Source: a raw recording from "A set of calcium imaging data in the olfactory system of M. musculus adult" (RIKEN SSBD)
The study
In vivo two-photon GCaMP imaging (Olympus FV1000) of the adult mouse olfactory system, from sensory neurons to mitral/tufted cells. The collection was made to compare activity during nasal airflow (natural breathing, artificial sniffing or continuous flow) and during odors at several dilutions.

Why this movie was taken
It is one of many odor trials, not chosen for what it shows. A living, tracheotomized mouse, with GCaMP3 in mitral/tufted cells (dendrites in glomeruli, inferred), gets valeraldehyde 1:100 (inferred from the file label) for 12 s. Artificial sniffing is one cycle per 0.6 s (inferred). Stimulus times are not recorded; onset near 55 s is inferred from sampled trials of the series, so the end would be near 67 s. Both panels show the same 489 x 24 µm strip, 0.66 µm per pixel. Top: fluorescence, smoothed. Bottom: dF/F against the 48-53 s mean, blurred: black no change, red +30%, yellow +80%, white +150% or more, blue -25%, cyan -50%. The 255 frames are 0.110 s apart, each the mean of 3 scans, from 48.0 to 75.9 s of an 81 s recording. Motion and bleaching are uncorrected, detector offset is not subtracted, and the narrow strip cuts through structures.

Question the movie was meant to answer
Does fluorescence change along the strip around the odor exposure and with the sniff cycle, and if so where, when and in which direction?

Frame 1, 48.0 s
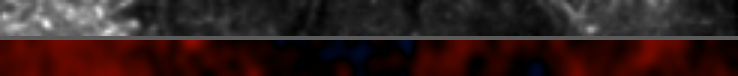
Mitral and tufted cells, the output neurons of the olfactory bulb, each send an apical dendrite into a glomerulus, where it branches into a tuft and receives glutamate from the axons of sensory neurons that generally share one odorant receptor. Periglomerular and short-axon cells shape that input, partly by inhibition. Depolarization and spikes let calcium into the dendrites, and GCaMP3 brightens within tens of milliseconds and fades over a few hundred (the indicator alone releases calcium with a half-time near 0.13 s at body temperature, PMC4630588), so responses to 0.6 s sniffs should partly merge but stay visible as ripples. Artificial sniffing draws air through the nose independently of breathing, and airflow alone can drive some sensory neurons. Valeraldehyde will test which tufts are excited, suppressed or left alone.

The strip probably crosses several glomeruli. A dense, bright tuft about 90 µm long at one end fits part of one glomerulus; dimmer neuropil fills the middle, and fine processes converge near a bright spot toward the other end. Resting brightness reflects indicator expression and focus as well as calcium, so it does not rank activity. Before the inferred odor onset, the bright tuft and several other regions sit modestly above their 48–53 s mean, while the middle is near or slightly below it. This could be a sniff-locked or spontaneous calcium rise, but bleaching or tissue motion could also contribute, and one frame cannot separate them.

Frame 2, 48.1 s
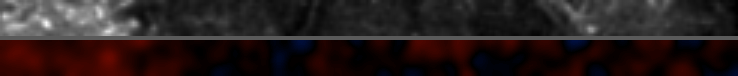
The mitral/tufted tufts begin a small, shared decline over this 0.11 s, still before the inferred odor onset. The dense tuft slips from about +11% to +7%, the neuropil beside it from +4% to +1%, and the neuropil around and beyond the converging processes drops further, from +6–9% to +1–3%. One compartment in the middle stays at its mean, so the decline is not uniform along the strip.

A calcium signal clearing after a sniff would do this. GCaMP3 itself can lose nearly half its signal in 0.11 s near body temperature (half-time about 0.13 s, PMC4630588), so falls of this size need no movement. Bleaching would not spare one compartment. Photon noise adds to the small patches in the dim middle, where they change places around the mean, and these should not yet be read as inhibition. A sniff rhythm needs several 0.6 s cycles to judge.

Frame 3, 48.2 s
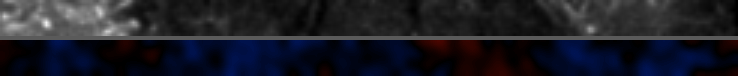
The mitral/tufted tufts continue a shared calcium decline, most likely the falling phase after a sniff, still before the inferred odor onset. The dense tuft goes from +7% to about −2%, and the neuropil beside it and around the converging processes falls to about −5%. The two ends of the strip do not fall in step: the neuropil around and beyond the converging processes is already low while the dense tuft is only reaching its mean, and one middle stretch beside a dark gap stays slightly above its mean.

Such staggered timing suits glomeruli receiving airflow-driven input at slightly different moments. The bright texture of the dense tuft keeps its place to within about 0.2 µm, so sideways movement is not the cause; a change in depth is harder to exclude, but it would be expected to dim the tissue together. Bleaching does not act this fast. A dip below a mean that itself includes sniff responses is not evidence of inhibition.

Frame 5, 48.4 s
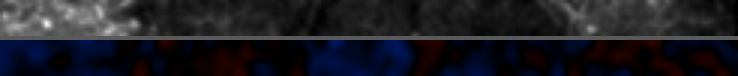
The mitral/tufted tufts reach the bottom of a brief trough and start up again, at different times in different compartments, still before the inferred odor onset. At 48.3 s the dense tuft and the neuropil around the converging processes are about 9% below their means. By 48.4 s the neuropil beside the dense tuft and beyond the converging processes is back at its mean, while the dense tuft is still about 4% low and a middle stretch next to the dark gap has barely moved, at about −6%.

That order, with the middle stretch last, is what sniff-driven input arriving with different delays would give. A common cause such as a heartbeat, a breath or a flicker in excitation should lift all compartments together, and the varicosities stay in place sideways. GCaMP3 is fast enough for both the fall and this recovery. A repeat at the 0.6 s sniff period would settle it; the dip should not be read as inhibition.

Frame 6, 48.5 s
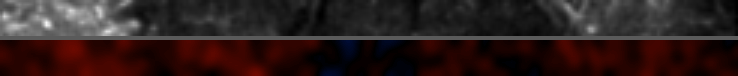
The mitral/tufted tufts take up calcium again, completing a rise from the trough about 0.2 s earlier, still before the inferred odor onset. The dense tuft goes from −4% to about +7%, and the neuropil beside it and around the converging processes reaches +6–7%. The middle stretch that had stayed low has only climbed back to its mean, so it follows the others by about a frame, and its lag gives no support for sustained inhibition.

Airflow-driven glutamate input reaching several glomeruli during one sniff explains the rise, its speed and its staggered arrival. The two high points, at 48.0 s and now, lie about 0.5–0.6 s apart, as the 0.6 s sniff period predicts. One cycle cannot exclude a coincidental breath, but with the tuft's texture fixed in place to within about 0.2 µm, tissue movement is not the simpler explanation.

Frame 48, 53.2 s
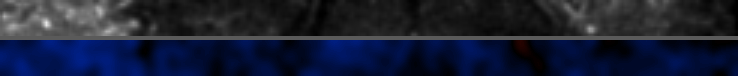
The mitral/tufted tufts follow airflow through the nose, sniff after sniff, with no lasting change over these 4.7 s, still before the inferred odor onset. The swing seen at the start has repeated every 0.60 s: about ±9% in the dense tuft, ±7–8% around and beyond the converging processes, ±6% in the neuropil beside the tuft, and only about ±4% in the two compartments flanking the dark gap in the middle. The strip is now mostly below its mean because this is a trough; the previous one came about 0.6 s earlier.

The compartments keep their order within each sniff. The neuropil around and beyond the converging processes rises first, the dense tuft follows by about 0.05 s, and the middle compartment nearer the tuft by about 0.1 s. Differing strength and timing fit glomeruli with different airflow sensitivity, as in other anesthetized mice, where calcium in many tufted and some mitral cells locks to sniffs (PMC7378796). The texture moves sideways by less than 0.1 µm with the rhythm, so movement can add little. The troughs do not show inhibition.

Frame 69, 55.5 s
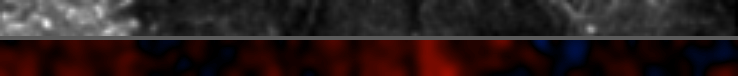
Different mitral/tufted glomerular compartments respond at different moments of the airflow rhythm, and the middle ones are now starting to respond to something new, probably valeraldehyde, close to the inferred onset. Through this interval the 0.6 s ripple has gone on as before. At 54.9 s most of the strip was again low, three sniffs after the trough at 53.2 s. The neuropil beside the dense tuft then rose first, stopping at a sharp border; the dense tuft followed about 0.1 s later, and most had returned near baseline by 55.4 s.

At 55.5 s the cells should be near the next trough, but a patch of middle neuropil about 20–25 µm wide, beginning at a dark gap between compartments, has reached +15–20%, and the compartment across the gap about +7%. The dense tuft is also about +5% where its rhythm would put it below its mean, while the neuropil around the converging processes and beside the tuft stays near its mean. Such local, out-of-rhythm excitation fits input to particular glomeruli. This is one frame, however, and persistence would support an odor response.

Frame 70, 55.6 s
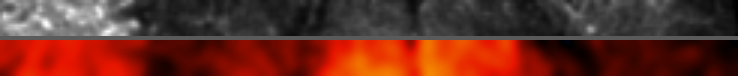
Mitral/tufted cells in at least two middle compartments are now strongly excited, probably by valeraldehyde reaching the sensory neurons with a sniff. The patch that led at 55.5 s has grown in 0.11 s to fill its compartment, about 65–70 µm, and the compartment across the dark gap, near baseline to slightly raised before, has joined it. Both reach roughly +40–60%, well above the earlier fluctuations, and the dense tuft climbs to about +30%.

Sharp flanks suggest glomerular limits: the neuropil toward the dense tuft rises only modestly, and that around the converging processes stays near its mean. Such selectivity, with dendritic texture largely in place, makes movement an unlikely main cause. The patch's head start may reflect earlier or stronger receptor input, or a subset of dendrites firing first. The converging processes' dip has reversed, further weakening any case for inhibition. Because airflow also drives these cells, repetition over coming sniffs is still needed.

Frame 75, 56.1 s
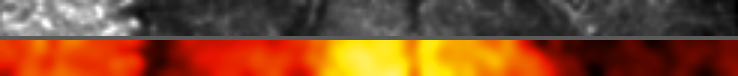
Valeraldehyde most likely now excites mitral/tufted cells over much of the strip, with different delays and strengths. The two middle compartments rise to about +75–80% within 0.1 s, and the one nearer the dense tuft peaks near +90% at 55.8–55.9 s. The neuropil between it and the dense tuft, which I had called only modestly responsive, was mainly late: it reaches +30–40% over the same 0.2 s, though it led the airflow-related rise at 54.9 s. This changed order suggests odor input with its own timing, probably reflecting receptor sensitivity or local circuitry.

By 56.0 s the active compartments have fallen only partly, and at 56.1 s they rise again, 0.6 s after the first odor-related rise. That fits a second sniff adding to calcium and GCaMP3 signal not yet cleared. The neuropil around the converging processes keeps its ordinary airflow ripple, lifted by only a few percent: between sniffs it now falls to about +2%, where before odor it fell to about −10%. That is weak excitation, or some out-of-focus light from its neighbours, and not inhibition.

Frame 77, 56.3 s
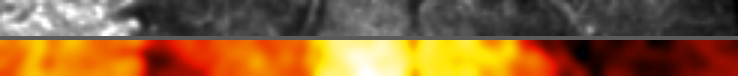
Mitral/tufted cells add a second sniff's excitation to calcium left from the first, supporting the summation proposed at 56.1 s. The middle compartment nearer the dense tuft climbs from about +85–90% to roughly +120–140%, clearly past its first peak. Its partner across the dark gap reaches about +80–90%, the dense tuft +55–60%, and the neuropil between them +45–50%. Most of the rise comes within 0.1 s; then all but the strongest compartment nearly level off. That fits a brief burst of receptor input, with GCaMP3 probably still catching up, although facilitation or growing odor concentration could also enlarge the second response.

The neuropil around the converging processes takes only a small share: it reached about +12% at 56.2 s, a few percent above its airflow peaks before odor, and is already at +8%. It therefore again turns down before the dense tuft, as it does with air alone. One tiny patch just below the mean is too weak to show inhibition. The dim border beside the dense tuft rises late and only partly, perhaps from a few dendrites there or spillover of out-of-focus fluorescence.

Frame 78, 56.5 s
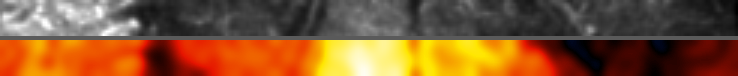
Mitral/tufted cells are probably between bursts of sniff-driven input, with calcium and GCaMP3 signal beginning to decline but far from cleared. The dense tuft slips from about +55–60% to +45–50%, and the compartment across the dark gap also dims slightly, while the strongest middle compartment still holds above +100%. This compartment also ran about 0.1 s behind the earliest neuropil with air alone, so part of its persistence is probably later timing within the sniff; longer firing, a larger calcium load or slower clearance could add to it.

The dim border beside the dense tuft drops from about +16% to +7–8%, roughly the same number of points as the tuft. It already rippled by about 5% with each sniff before odor, so a few airflow-driven dendrites, spillover from the tuft, or both would explain it. Around the converging processes, a thin oblique streak and a small patch dip slightly below the mean, while the neuropil around them stays at about +5%. The streak follows the processes, and the tissue there has shifted by roughly 0.3 µm, so displacement explains it better than suppression.

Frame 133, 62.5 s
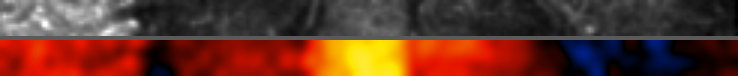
Mitral/tufted cells have adapted to valeraldehyde, which should still be on, while their calcium keeps following every sniff. Ten sniff periods after the previous frame, the strongest middle compartment has dropped from above +100% to about +75–80%, and its partner across the dark gap has fallen by roughly half, to about +35%. The decline holds when whole sniff cycles are compared, from about +105% to +72% in the strongest compartment and from +73% to +35% in its partner. It has been gradual, starting within about two seconds of onset. The dense tuft's plateau sinks too, yet its swing stays at about ±14%, so the sustained level fades more than the sniff-by-sniff response.

Unequal loss argues against bleaching, and the dim border is back near its pre-odor level rather than below it. Receptor adaptation, presynaptic inhibition by periglomerular cells or vesicle depletion could each reduce the drive; after longer odor exposure in other mice, glomerular habituation was traced mainly to the sensory neurons (PMC4585128).

The neuropil around the converging processes, now at about −6%, is in the falling part of the same ±7% airflow ripple it had before odor. Its small early elevation is gone, and its fine processes have drifted by about half a micrometre or more, so suppression need not be invoked.

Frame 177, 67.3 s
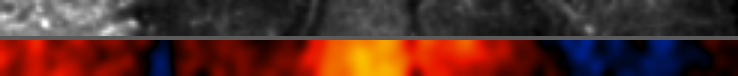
Mitral/tufted cells have settled into a sustained, sniff-modulated response to valeraldehyde, with little further adaptation over eight sniff periods. The strongest middle compartment is lower now, at about +60%, but it swung from roughly +45% at 66.9 s to about +75% at 67.1 s, more than the gap from the previous frame. Averaged over a sniff it has lost only about a tenth, and its partner across the dark gap nothing. The dense tuft likewise climbed from near +10% to +35–40% and then lost about half. It rose mostly in the first 0.1 s, while the strongest compartment gained more in the next, suggesting different input timing. Troughs at 54.9, 62.1 and 66.9 s fit multiples of 0.6 s, and every sniff between them gives a rise, so the locking is firm.

The neuropil around the converging processes turned up first, near +4% at 67.0 s, and had fallen below its mean by 67.3 s while the strongest compartment was still well raised. It leads by about 0.1 s with the same swing it had in air alone, which points to its own airflow input rather than shared movement or suppression. Odor offset, inferred near now, cannot yet be recognised.

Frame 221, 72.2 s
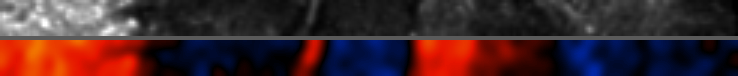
Mitral/tufted cells have lost their valeraldehyde drive, supporting an odor offset near 67 s, and the glomeruli then part ways. The strongest middle compartment made its last large rise at 67.1 s, the twentieth since onset; the next sniff drew none, and its signal decayed with a time constant of about 0.5 s to baseline near 68.2 s. By 70 s it lay about 10% below its mean and has stayed there, with only the weak airflow ripple it had before odor. Inhibition, sensory adaptation or spike-driven afterhyperpolarization could hold it down.

The dense tuft and the part of the partner compartment next to the dark gap instead fell to about +2% and −6% near 68.1 s, then climbed again over the next few sniffs to peaks of nearly +50% and +40% by 69.6 s. Drop first, rise later argues for an off response or release from lateral inhibition over odor simply lingering; juxtaglomerular neurons can signal odor offset (PMC3578271). The tuft still swings with each sniff, from +17% at 71.7 s to +45% at 71.9 s. A thin process bordering the silenced compartment also stays raised, so neighbouring dendrites keep separate inputs.

The converging-process neuropil, back at its pre-odor level on average, still peaks before the dense tuft, fitting its own airflow input.

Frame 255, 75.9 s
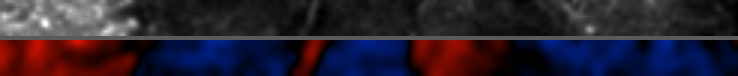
Mitral/tufted cells are still following the sniff rhythm in all compartments about nine seconds after the inferred odor offset, while the late excitation of the dense tuft slowly fades. The tuft's present level of about +12% is a trough. In the latest cycle it climbed from roughly +11% at 75.3 s to nearly +40% at 75.6 s, so its swing of about ±14% persists on a plateau that has slipped only from about +32% to +26% since 72 s. The partner compartment fades alongside it. A fading rebound would fit.

The neuropil around the converging processes again rises and falls about 0.1 s ahead of the tuft and is back at its mean at 75.7 s while the tuft and partner compartment remain high, strengthening the case for distinct airflow inputs. Its present dip, like that of the neuropil beside the tuft, is only the trough; averaged over a sniff both are near their pre-odor level.

The formerly strongest compartment stays about 8% below its mean, its rhythm as weak as before odor. So long an undershoot makes brief spike afterhyperpolarization less likely than my earlier note allowed, and bleaching fits poorly because its neighbours have not sunk; lasting sensory adaptation or inhibition remain possible. Full recovery is not seen before the movie ends.

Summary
Sensory axons excite mitral/tufted dendrites within glomeruli, local circuits shape that input, and GCaMP3 reports the resulting calcium with a lag. Before odor, the compartments already rippled every 0.60 s, by about ±4–9%, in a fixed order, which fits airflow-driven input. From 55.5–55.6 s, two middle compartments switched on sharply. The dense tuft rose with them and the neuropil between followed, while the converging-process region was lifted by only a few percent. A second sniff lifted the strongest compartment to about +120–140% at 56.3 s. Twenty sniffs, twelve seconds' worth, each gave a rise there, on a plateau that sank from about +105% to +62%, consistent with adaptation. The last came at 67.1 s, and the signal then decayed with a time constant near 0.5 s, fitting odor offset plus clearance. The strongest compartment settled about 10% below its mean. The dense tuft and part of the partner compartment dropped to baseline near 68.1 s, then rose again to sniff peaks of nearly +50% and +40% by 69.6 s. At 75.9 s this late excitation was fading but still present, also in a thin process; the other neuropil had returned to its pre-odor average.

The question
Yes for excitation and for the sniff cycle. Fluorescence rises around the inferred exposure, most in the two middle compartments: 55.6 s shows onset, 56.3 s the strong response, 62.5 s its uneven adaptation, and the kymograph its roughly 12 s duration. Every compartment ripples at 0.60 s before, during and after odor. The ripple grows with odor from about ±4% to ±17–19% in the strongest compartment and hardly changes around the converging processes. Sideways movement at this rhythm is under 0.1 µm, so it is not the main source; small depth movements cannot be fully excluded. The one lasting decrease is the undershoot of the strongest compartment, which could be inhibition or adaptation; bleaching fits poorly because neighbouring neuropil did not sink. Dips around the converging processes are airflow troughs plus a slow drift of about 1 µm. Three other valeraldehyde trials of the series repeat the onset, undershoot and late rise. Stimulus and sniff times are unrecorded, and without an odor-free trial valeraldehyde remains the likely, not proven, cause.

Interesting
The dense tuft and part of the partner compartment first lose their odor response and then rise again, while the strongest compartment is depressed. An off response or release from lateral inhibition fits this order better than lingering odor. I am confident of the divergence, which the other trials share, and unsure of its cause. Local GABA-receptor block and measured odor offset could test it.

A thin process between the strongest compartment and the neuropil beside the tuft stays raised, about +13% on average at the end, while the tissue on either side is at or below its mean. It may be a dendrite serving another glomerulus. I am fairly confident of the signal, since a drift of about 1 µm cannot double the process's brightness, but not of its origin. Tracing of single labelled cells would help.

Compartments peak at different sniff phases, and odor changes the order. The neuropil beside the dense tuft follows the earliest region by about 0.01 s in air, 0.07 s during odor and 0.02 s afterwards, and the other trials agree. Airflow and odor therefore probably reach these cells with separate timing. Confidence is good for the shift and moderate for its cause. Faster imaging with recorded airflow, and sensory-axon imaging, could tell receptor input from local inhibition.

